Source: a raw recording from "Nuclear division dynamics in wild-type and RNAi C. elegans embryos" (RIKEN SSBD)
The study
This recording comes from a public collection (RIKEN SSBD, project 2) of 3D time-lapse recordings of early C. elegans embryos, either wild type or with one gene silenced by RNAi. The collection was made to measure nuclear division dynamics.

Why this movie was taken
It is one recording of many, not chosen for what it shows, so it may be uneventful. The embryo was treated with RNAi against mel-32 (C05D11.11). The same listing holds other mel-32 RNAi embryos and wild-type (N2) embryos for comparison.
What is shown: label-free DIC, with no fluorescent marker; contrast comes from optical differences within the specimen. The six panels are six focal planes of the same embryo, 3.5 µm apart, in reading order, so a nucleus can pass from one panel to the next. Scale 0.158 µm per pixel. Anterior is not marked. There are 169 frames, 40 s apart, from 0 to 112.0 min; time zero is the start of the recording, and time since fertilisation is not recorded. Each frame was shrunk and divided by its median brightness, so overall brightness changes over time cannot be read. In this copy 141 frames are missing and black, leaving about 28 usable, so black frames are not events and much of the time course cannot be followed.

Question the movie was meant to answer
When and where do nuclei divide in an early embryo after mel-32 RNAi, and does this differ from wild type?

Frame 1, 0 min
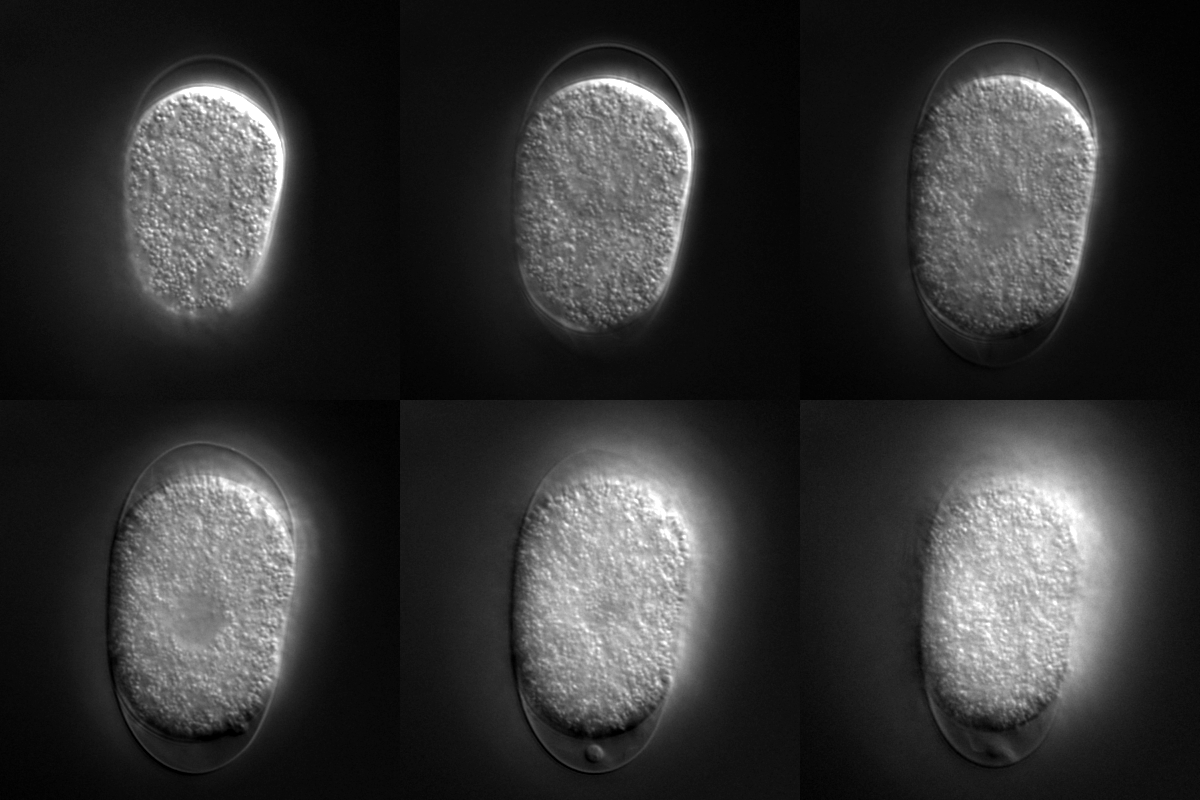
The embryo is a one-cell C. elegans zygote, probably at or close to its first mitosis. A single yolk-granule-filled cell sits inside the eggshell with no furrow in any plane. In the two middle planes a smooth zone lies near the cell centre. Spindles and nuclei both exclude granules, but this zone lacks the crisp rim of an intact nucleus, so I read it as joined, centred pronuclei whose envelopes are breaking down, or an early spindle. The small round body in the fluid-filled gap at one end is probably a polar body; these usually mark the anterior, so that end is tentatively anterior.

Normally, PAR polarity shifts the first spindle toward the posterior, giving a larger AB cell and a smaller P1. Fast, growth-free cycles follow, with AB dividing before P1. The cell relies on maternal RNAs, proteins and nutrients to copy its DNA quickly.

mel-32 encodes serine hydroxymethyltransferase, which makes glycine and supplies one-carbon units for thymidylate and purines. Its maternal loss is embryonic lethal, reportedly with arrest around 100 cells. The test is whether depletion slows or disorders these divisions, perhaps through short nucleotide supply. Nothing here looks clearly abnormal, and one frame cannot show timing.

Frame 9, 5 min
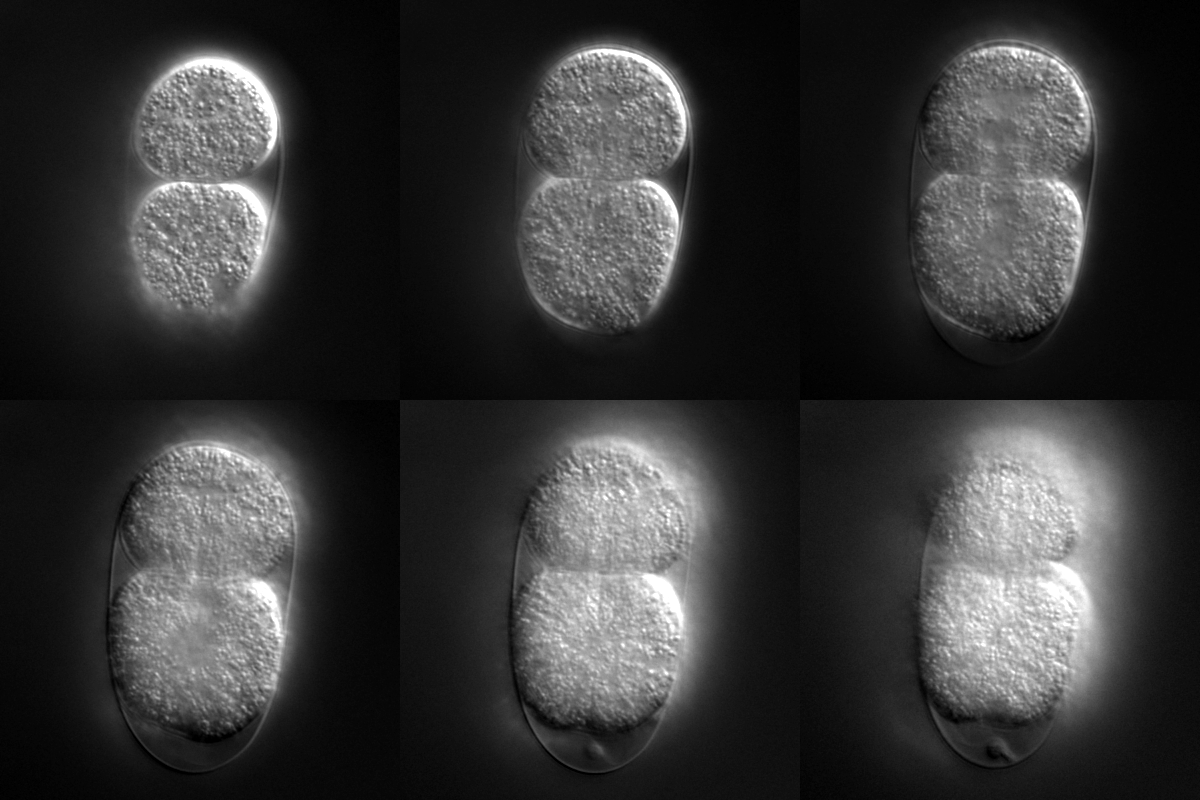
The zygote has completed its first mitosis and is finishing cytokinesis. By 3 min the granule-free zone had stretched along the long axis and one flank had begun to indent, as expected for an anaphase spindle with the actomyosin ring starting to contract. By 5 min a furrow separates two cells in every plane. This supports my earlier reading of the central zone as nuclear envelope breakdown or an early spindle.

The larger cell lies at the polar-body end, which supports calling that end anterior: it is AB, and the smaller is P1. Cortical pulling on astral microtubules, stronger posteriorly under PAR control, probably displaced the spindle. The granules form rays around a clear centre in AB, and P1 has a flattened clear band, probably its spread posterior centrosome. Neither cell shows a crisp nucleus, so they are probably in telophase.

Mel-32 RNAi has not visibly blocked this division or its asymmetry; any nucleotide shortage may emerge later.

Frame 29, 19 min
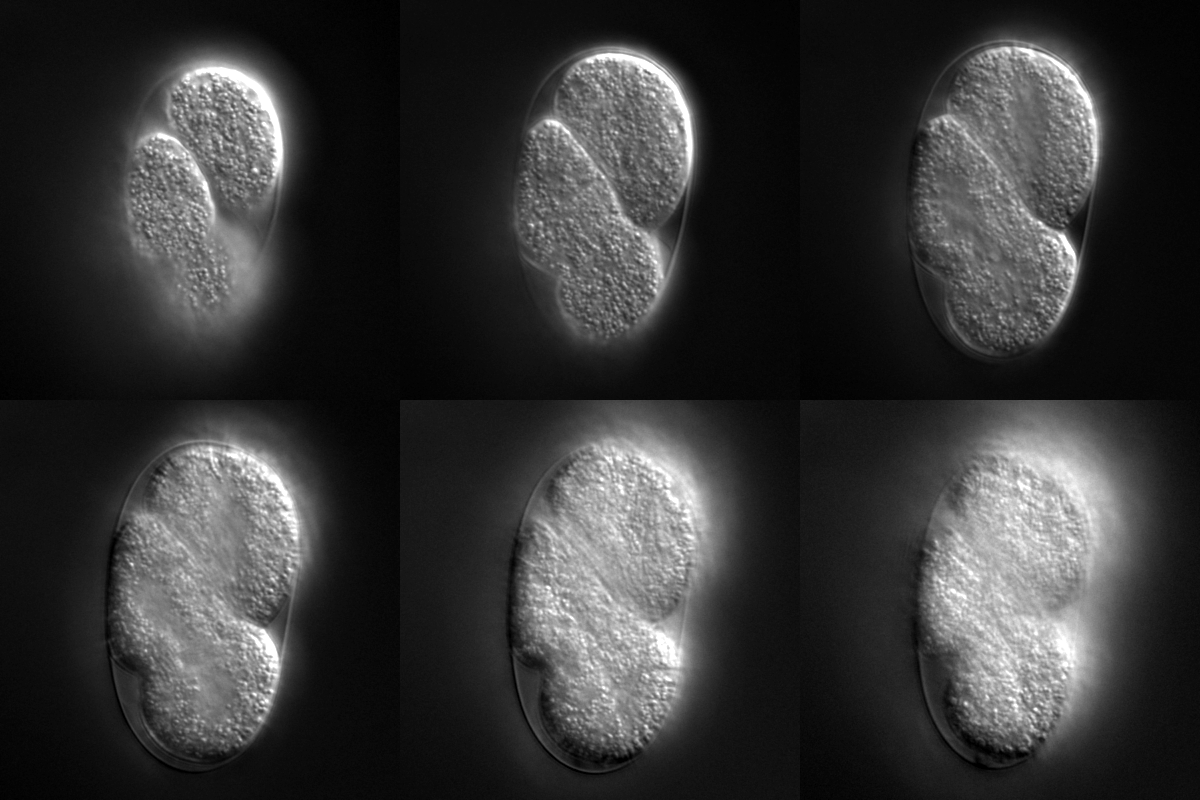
AB is now in cytokinesis, while P1 has not begun to furrow, so the normal order, with AB ahead of P1, is holding. Both cells had rebuilt round, granule-free nuclei by 9 min, so they passed through a full interphase before this mitosis. AB has stretched obliquely and is pinched on both flanks, with a granule-poor area in each lobe, as expected when anaphase has separated the spindle poles and an actomyosin ring is constricting between them. The neck is still broad, so the split is incomplete.

AB's spindle normally forms across the long axis, then skews as the elongating cell is confined by the eggshell. Here one lobe has slid posteriorly beside P1 and probably becomes ABp, marking the future dorsal side; the anterior lobe is probably ABa.

P1 is also elongated and oblique, with a long clear zone and no crisp nuclear rim, so it is probably in mitosis.

About 13 min separate the first cytokinesis from AB's, against about 12 min at matched stages in two wild-type recordings of the same collection. Any mel-32 delay so far is therefore small, and the missing frames hide the exact onsets.

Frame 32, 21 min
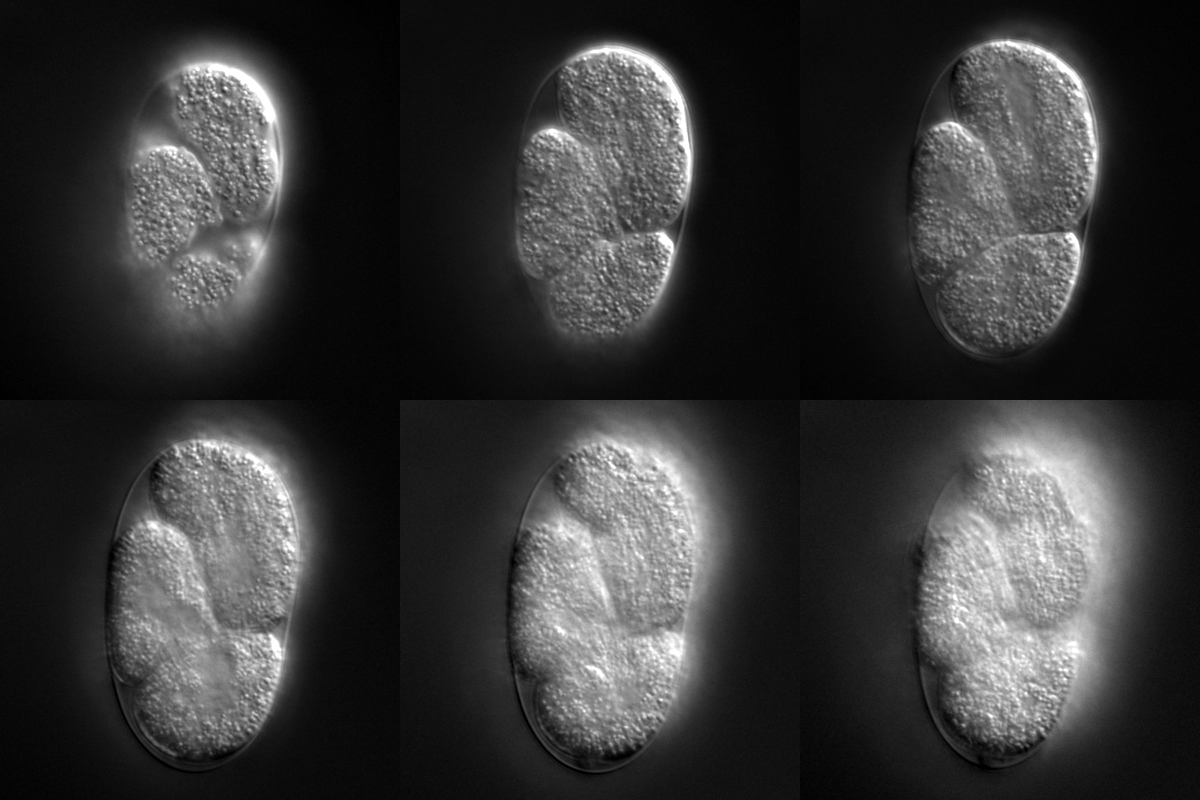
AB's cytokinesis has closed across the upper planes, so the embryo now has essentially three cells: ABa at the anterior end, ABp along the flank, and P1 still undivided. The broad neck seen at 19 min has become a sharp cell boundary there, so the actomyosin ring contracted within about two minutes. In deeper planes a hazy, granule-poor bridge still seems to link the daughters, so closure may be uneven, although the boundary could simply be tilted or blurred.

P1 has lengthened toward ABa and now meets it along a flattened face, opposite ABp. Its clear band runs along the cell's length, suggesting a late metaphase or anaphase spindle, but it has no convincing furrow. That axis would place EMS next to ABa and ABp, on the future ventral side, and P2 at the posterior end.

AB still leads P1 by at least about two minutes, close to the usual wild-type lag. P1 has entered mitosis, so mel-32 depletion has not visibly blocked its cycle.

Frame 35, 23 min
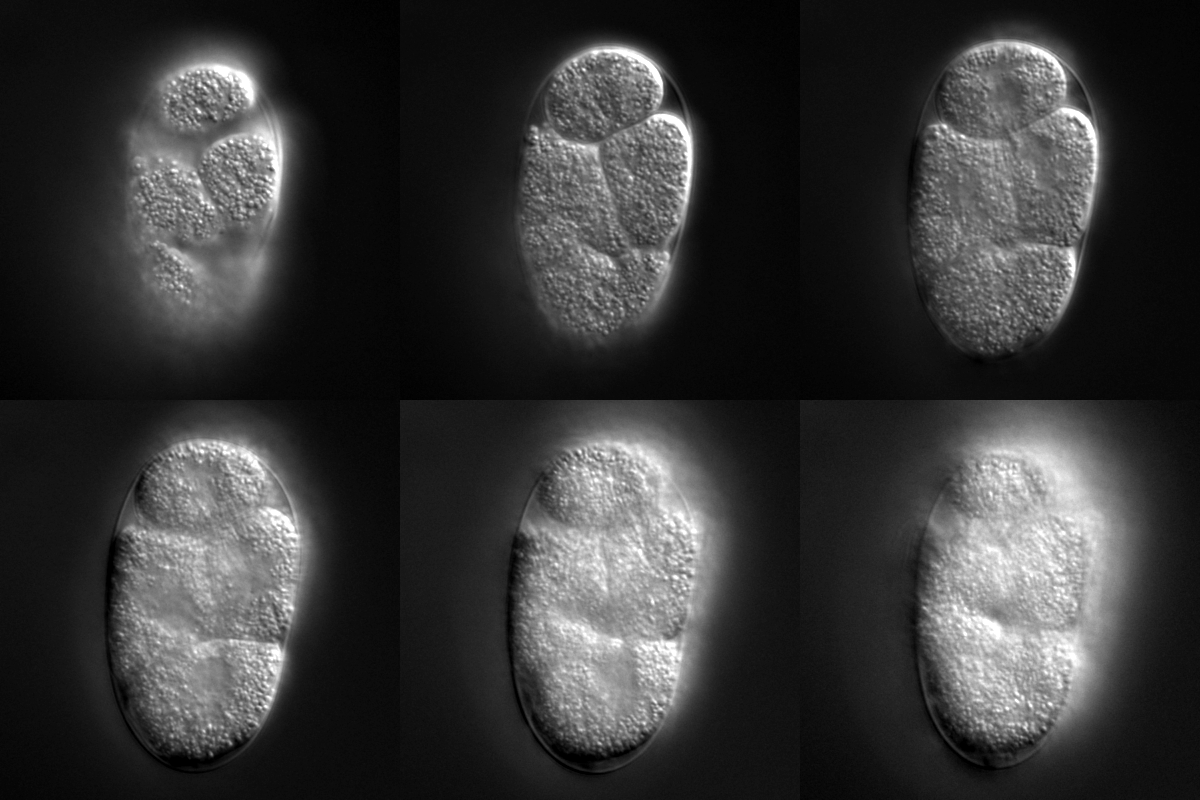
P1 has divided between 21 and 23 min, bringing the embryo to the four-cell stage. A sharp boundary, clearest in the upper planes, now cuts across the formerly long P1, leaving a rounded P2 at the posterior end and EMS on the future ventral flank. P2 looks somewhat smaller, as expected from polarised P1 division. This supports the late metaphase or anaphase spindle reading.

ABp has lengthened toward the posterior, filling space beside the dividing P1 and now meeting P2. The cells have settled into the familiar diamond: ABp and EMS both touch P2, with ABa anterior. In wild type, these contacts let P2 signal through Notch to ABp and through Wnt and other pathways to EMS; DIC cannot show whether signalling is occurring.

A clearer ABa–ABp boundary in the deeper planes suggests that division is finishing there too. No crisp nuclei are evident. P1's lag behind AB, roughly 2–4 min, shows no gross mel-32 defect.

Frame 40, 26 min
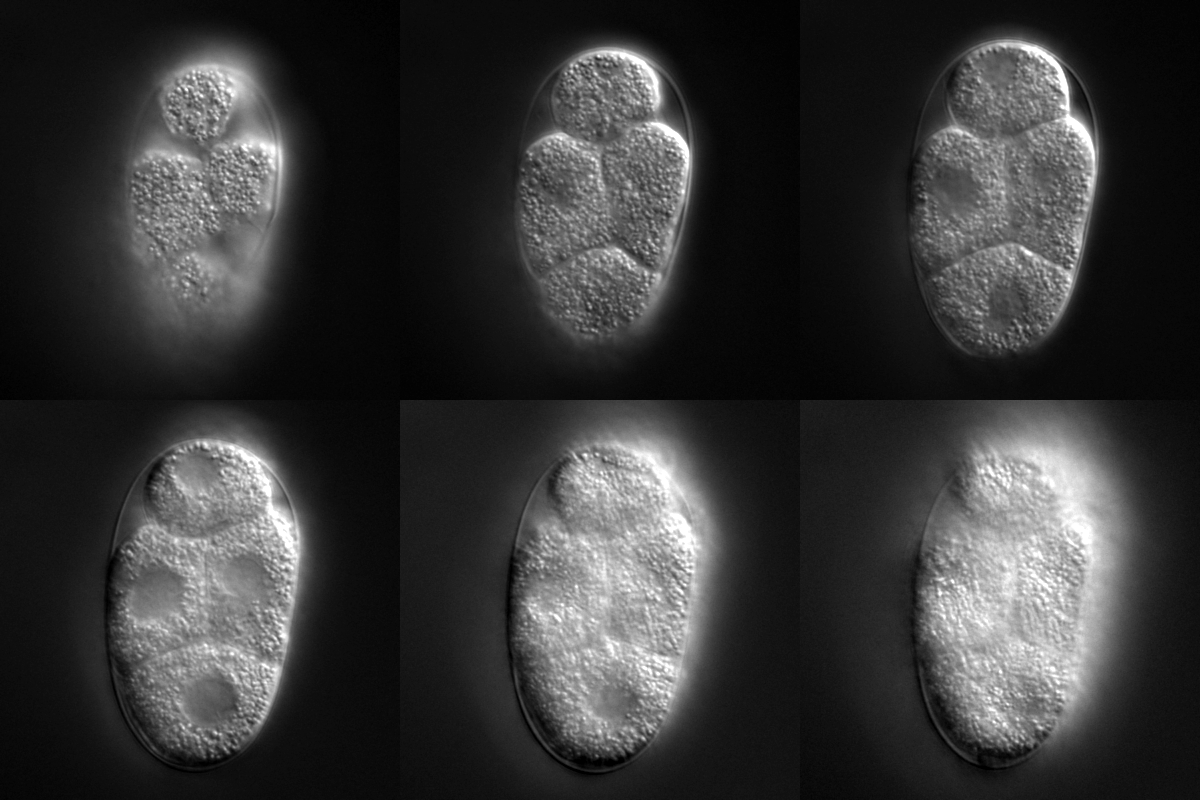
All four cells have left mitosis and are rebuilding nuclei, with the AB daughters ahead of the P1 daughters. ABp already has a smooth, granule-free disc by 25 min, and ABa has one in the deeper planes; by 26 min both are round and well outlined. EMS and P2, born a few minutes later, still hold softer-edged clear areas, so AB's lead over P1 has carried into the next cycle. As the envelopes re-form, nuclear import swells the nuclei and pushes yolk granules aside.

The cells are also relaxing from cytokinesis. ABp and EMS have rounded at their posterior ends, leaving fluid-filled gaps beside P2, and ABa's posterior face has become a dome nestled against both ABp and EMS. Cortical tension and adhesion probably set these shapes, and P2 still touches both ABp and EMS, as its signalling to them requires.

With essentially no gap phases here, the nuclei are probably copying DNA now, the step where short thymidylate and purine supply could act. DIC cannot show replication, so the next division times will be the test. The single nucleus in each AB daughter gives no sign of gross missegregation at AB's division; the softer EMS and P2 nuclei are harder to judge.

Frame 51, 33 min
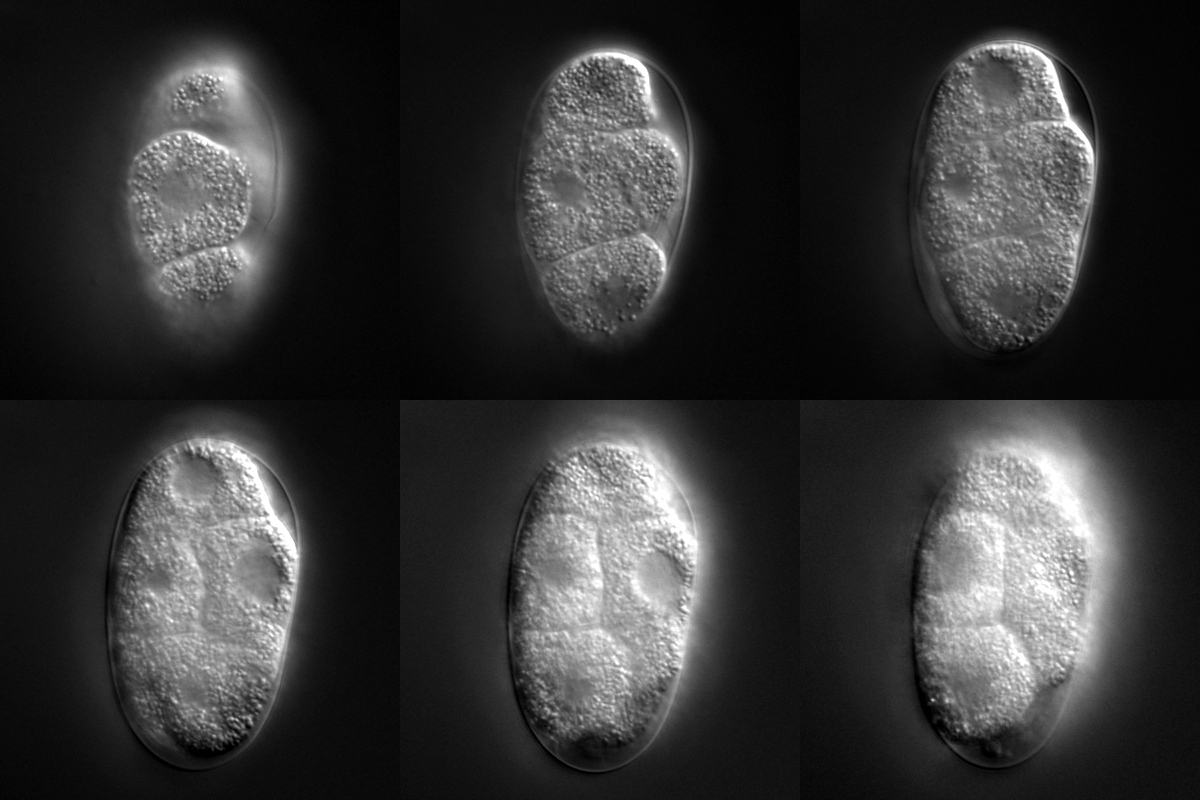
ABa and ABp are in mitosis while EMS and P2 are still in interphase, the normal order. ABp shows broad, hazy clear zones in its shallowest and deepest planes with only a small granule-free spot between, as expected for a late anaphase spindle seen end-on, with its separated poles near opposite surfaces. ABa has paired hazy zones at two depths as well. Both spindles therefore point through the depth of the embryo, which fits the left–right division of the AB daughters. I see no furrow yet. EMS and P2 each hold a large, sharply outlined nucleus, consistent with continued import and late interphase.

The cells have also repacked. P2 has spread along the shell, closing the gap on one flank. ABp now spans the width in the shallowest plane, while EMS lies deeper and reaches forward beside ABa. This could be a partial turn about the long axis, or ABp lengthening along its spindle and pushing EMS inward; chiral cortical flows accompany early AB-lineage divisions in other embryos (PMC7394549), but DIC does not show them here.

About 14–15 min separate AB's furrow from this anaphase, against about 12–13 min in two wild-type recordings. Any mel-32 lag is thus only a minute or two, too small to read from one embryo.

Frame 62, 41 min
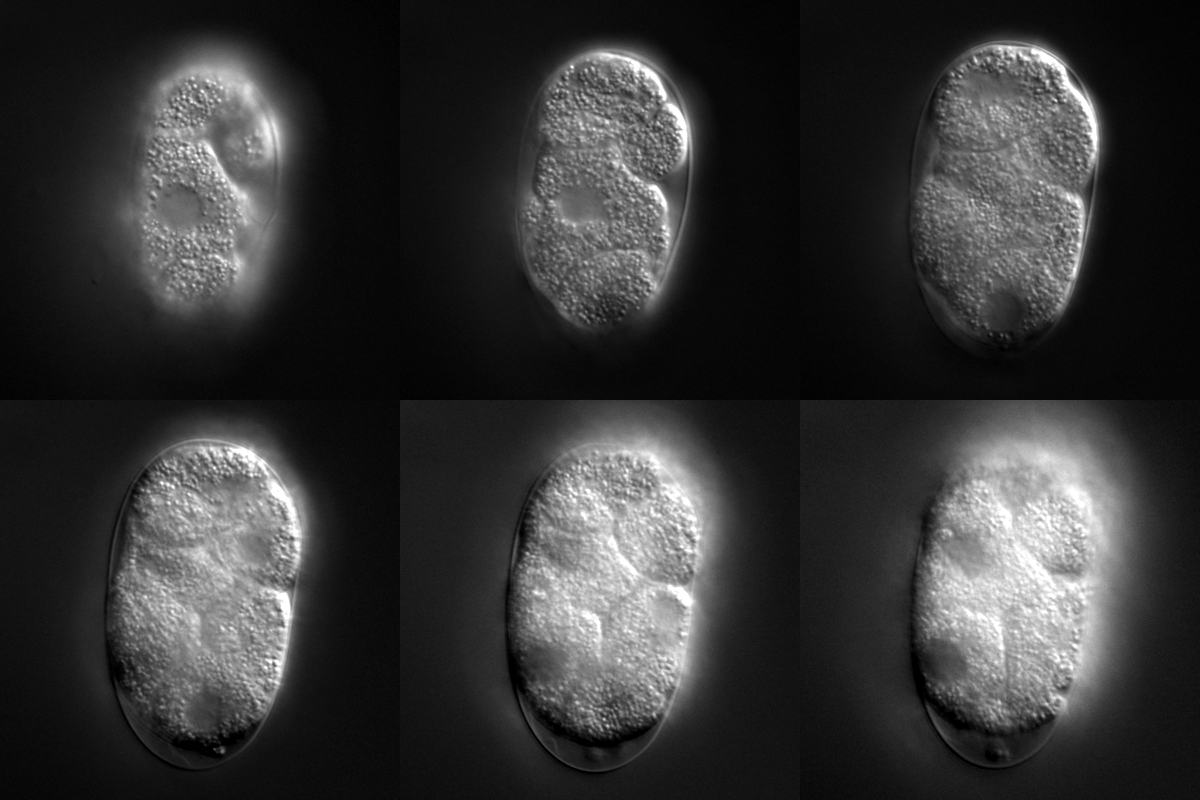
ABa, ABp and EMS have all divided and P2 is now in mitosis, so the embryo has about seven cells. Four nuclei fit the AB granddaughters: one in the shallow middle cell and one deep on the same side, from ABp, and one near the polar-body end with another deep beside it, from ABa. Each pair is separated in depth, which supports the depth-directed spindles.

EMS has been replaced along the opposite flank by two nucleated cells. The posterior one, bulging next to P2, is probably E, and the one ahead of it probably MS.

P2 is still one broad cell at the posterior end, but its large outlined nucleus has gone and a granule-poor band lies across it, as expected for a spindle. P2 is therefore following the AB daughters and EMS, the usual order, although the other mitoses themselves fell in the gap.

The re-formed nuclei show that mel-32 depletion has not blocked this round. P2 is dividing about 19 min after P1's furrow, close to the 18–19 min between P1's and P2's furrows in two wild-type recordings, so any delay here is short.

